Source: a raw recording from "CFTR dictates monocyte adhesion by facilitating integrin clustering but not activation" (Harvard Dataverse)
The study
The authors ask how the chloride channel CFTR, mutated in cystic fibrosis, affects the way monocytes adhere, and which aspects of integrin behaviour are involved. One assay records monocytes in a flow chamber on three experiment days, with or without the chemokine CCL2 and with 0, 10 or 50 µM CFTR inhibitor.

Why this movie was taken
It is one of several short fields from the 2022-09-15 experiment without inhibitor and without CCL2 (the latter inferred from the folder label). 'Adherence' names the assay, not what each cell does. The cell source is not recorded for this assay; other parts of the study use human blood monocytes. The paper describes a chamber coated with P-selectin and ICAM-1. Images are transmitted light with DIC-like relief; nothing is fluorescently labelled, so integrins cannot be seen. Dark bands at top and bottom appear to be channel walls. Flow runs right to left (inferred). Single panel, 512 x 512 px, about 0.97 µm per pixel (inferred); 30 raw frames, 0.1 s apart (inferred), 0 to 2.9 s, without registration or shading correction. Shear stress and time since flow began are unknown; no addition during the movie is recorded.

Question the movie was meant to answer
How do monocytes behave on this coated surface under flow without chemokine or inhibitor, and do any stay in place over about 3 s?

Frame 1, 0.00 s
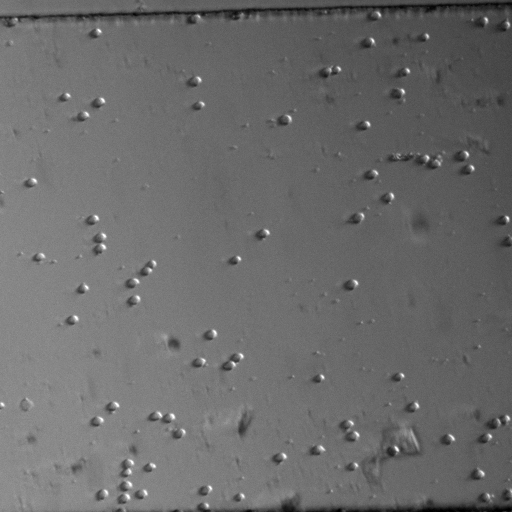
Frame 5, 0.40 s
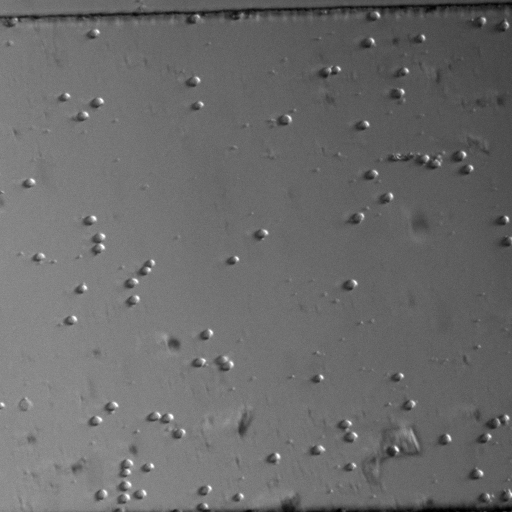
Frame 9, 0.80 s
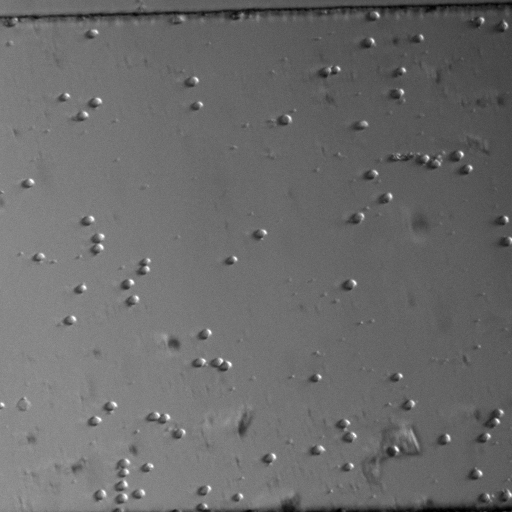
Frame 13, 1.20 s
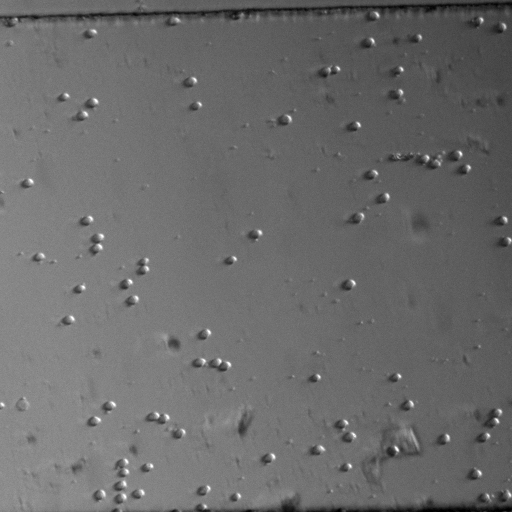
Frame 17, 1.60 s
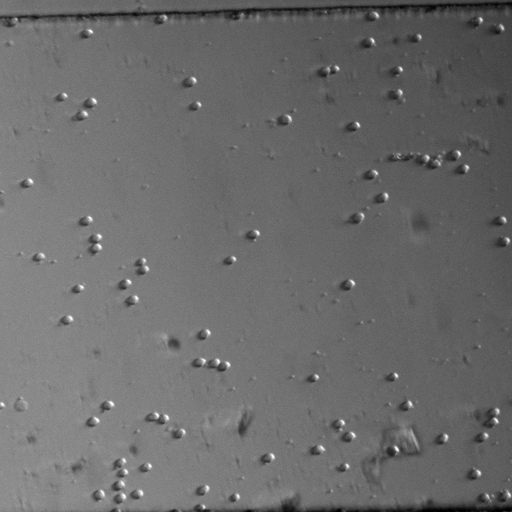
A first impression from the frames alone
One-diameter slips may be millisecond free flights that are re-caught, not slow slides. Seen: slips of about 12-13 µm occur within one frame, with softening or blur, and then the cell is slow again; the lost cell shows that unbraked motion here is about 1.6 mm/s. Inference: at that speed 12 µm takes only about 8 ms, so the quoted 100 µm/s is just a lower bound set by sampling. The cells may have been fully free and then recaptured within milliseconds. Alternatively a stretched membrane tether about 10 µm long may have limited the travel. The two differ: brief flight should leave a double image at both end positions, whereas a steady slide should smear evenly. Recapture after one diameter, against a loss with no recapture for over 300 µm, hints that a residual attachment decides the outcome.

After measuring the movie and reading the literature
Monocyte lurches mostly outlast a free flight
Monocytes creeping along an adhesive surface under flow sometimes lurch forward by about half to two cell widths, and in 13 of 16 lurches of isolated cells that could be tested the motion blur fits a slip lasting tens to hundreds of milliseconds better than a brief free flight that ends in a sudden stop.

What is missing comes first: no tether, bond or integrin is visible; the source paper could not be read; and the blur does not settle whether slipping cells brake, since a slow-down beat a steady slide in only 8 of 16 slips.

Monocytes on this surface mostly creep, about 0.2 px per frame, and a few lurch. Both named slips are real: a cell in a touching pair moved 13 px between frames 4 and 5, and a cell at the upper wall moved 14 px between frames 8 and 9 and then slipped again. Other cells stayed sharp.

Are they brief flights ending in capture? The lost cell's streaks join end to end across frames 26-28, so the shutter was open almost continuously and blur records where a cell spent its time. These are raw single-plane frames, not projections; adjoining streaks argue against blended frames. The 3 s excerpt limits numbers, and all times rest on an inferred 10 frames per second. The streaks also show about 0.6 mm/s just after release, so 12 µm would take about 20 ms, not 8.

I then fitted every isolated slip over 5 px in the five movies without CCL2. In 13 of 16 testable slips a drawn-out slip (median 120 ms) beat a flight to the endpoint by more than any simulated flight did; in 3 of 16 flight remained possible. The selection favours drawn-out runs, and a flight followed by fast creep was not modelled for these slips. The pair cell is different: it covered its first 8 px in 60 ms or less and then spread over the rest, so the first reader's flight is still possible for its start.

Lengths decline without a preferred value near 10 µm. Large slips were commoner in touching cells, 12 of 20 tracks against 116 of 463, but inspection weakens this to 10 of 18, or 8 of 16 at the strictest. One slipping pair was lost together, and slips were almost absent in the crowded CCL2 movie, so contact alone is not enough.

Forward jumps after tether rupture on P-selectin are known in neutrophils (PMC4928115; PMC8230032). What is left as new is slip duration in monocytes, a detail. I read this as a new case of a known kind: slips in isolated cells are usually resisted; the resisting structure is inference. Recording at 500-1000 frames per second with a membrane dye and PSGL-1 blockade would decide.

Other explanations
(1) Brief free flight and recapture at the endpoint. For: not separable in 3 of 16 isolated slips; the pair cell's first 8 px took 60 ms or less. Against: worse than alternatives in 13 of 16. About 12% as the usual form; about 35% that some slips include a brief free phase.
(2) Uniform slow slide with no fast phase. For: fits better than the slow-down in 8 of 16. Against: the pair cell's empty 1-6 px. About 35% for isolated slips; about 10% for the pair cell.
(3) Neighbour contact. For: tracks with slips over 8 px were touching a neighbour in 12 of 20 against 116 of 463 (odds ratio 4.5, p = 0.001); visible pivots. Against: 8 of 20 were alone; inspection found two doubtful identities (main track 75, field 5 track 63), giving 10 of 18 (p = 0.010), and also excluding two slow separations gives 8 of 16 (p = 0.038). Of 13 touching slips over 8 px, 10 ended within 14 px of a neighbour and 3 parted; one pair that slipped was then lost together (inhibitor field 4, track 120, frame 19). In the CCL2 movie half of cell-steps had a neighbour, yet slips were almost absent, so contact alone is not enough. About 45% as a contributor to pair slips; retention by the neighbour is untested.
(4) Artefact (jolt, frame blending, tracking). Under 3% for the named slips; some automatic lengths in touching groups are wrong.

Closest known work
PMC4928115 (opened) is nearest: mouse neutrophils on P-selectin at 10 dyn/cm2; a tether break is followed by a forward microjump (1.7 times the next displacement), larger when several break within about 0.5 s. Same: sudden advance during rolling on P-selectin. Differs: labelled tethers, other cells. Left as new: duration of slips from blur in monocytes, 13 of 16, a detail and not a new mechanism.
PMC8230032 (opened): review; jumps of about 2 µm after tether breakage, load passes to remaining tethers.
PMC2787012 (opened): simulated selectin-coated spheres pause and skip, with two Poisson skip scales (in the table rows seen, short 0.3-3.2 µm, long 13-46 µm). Same: variable skips. Differs: beads, simulation.
PMC8280113 (opened): KG1a cells on E-selectin; average tethers 18-30 µm. Differs: cell type and ligand.
PMC3656870 (not opened, abstract): tethers as units of THP-1 arrest on VCAM-1.

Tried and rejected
Withdrawn from the first version: 'usually braking' (8 of 16 only). Proposed double-image versus smear test: neither extreme fits all. 1.6 mm/s as free speed beside the surface: rejected. Preferred length near 10-12 µm: not found. Jolt or blended frames: rejected. Controls: sharp frames of the wall cell gave 0.99 at the old or 0.96 at the new position; a simulated double image gave mid share 0.02. The pair cell's sharp frames gave mid share 0.19-0.54 from creep and template mismatch, so mid share alone was not used. In a check the two-end fit was also worse for ordinary creeping frames, so it was not counted as evidence. Null for a check: 4 simulated flights per slip, ratios 0.97-1.29; noise set at 4 grey levels, without rotation, so it may be too lenient to my reading. Frame-level contact test (p = 0.003) has correlated frames. Cut-offs of 5, 8 and 14 px were chosen after seeing data; at 5 px, 17 of 34 against 111 of 449, p = 0.002.

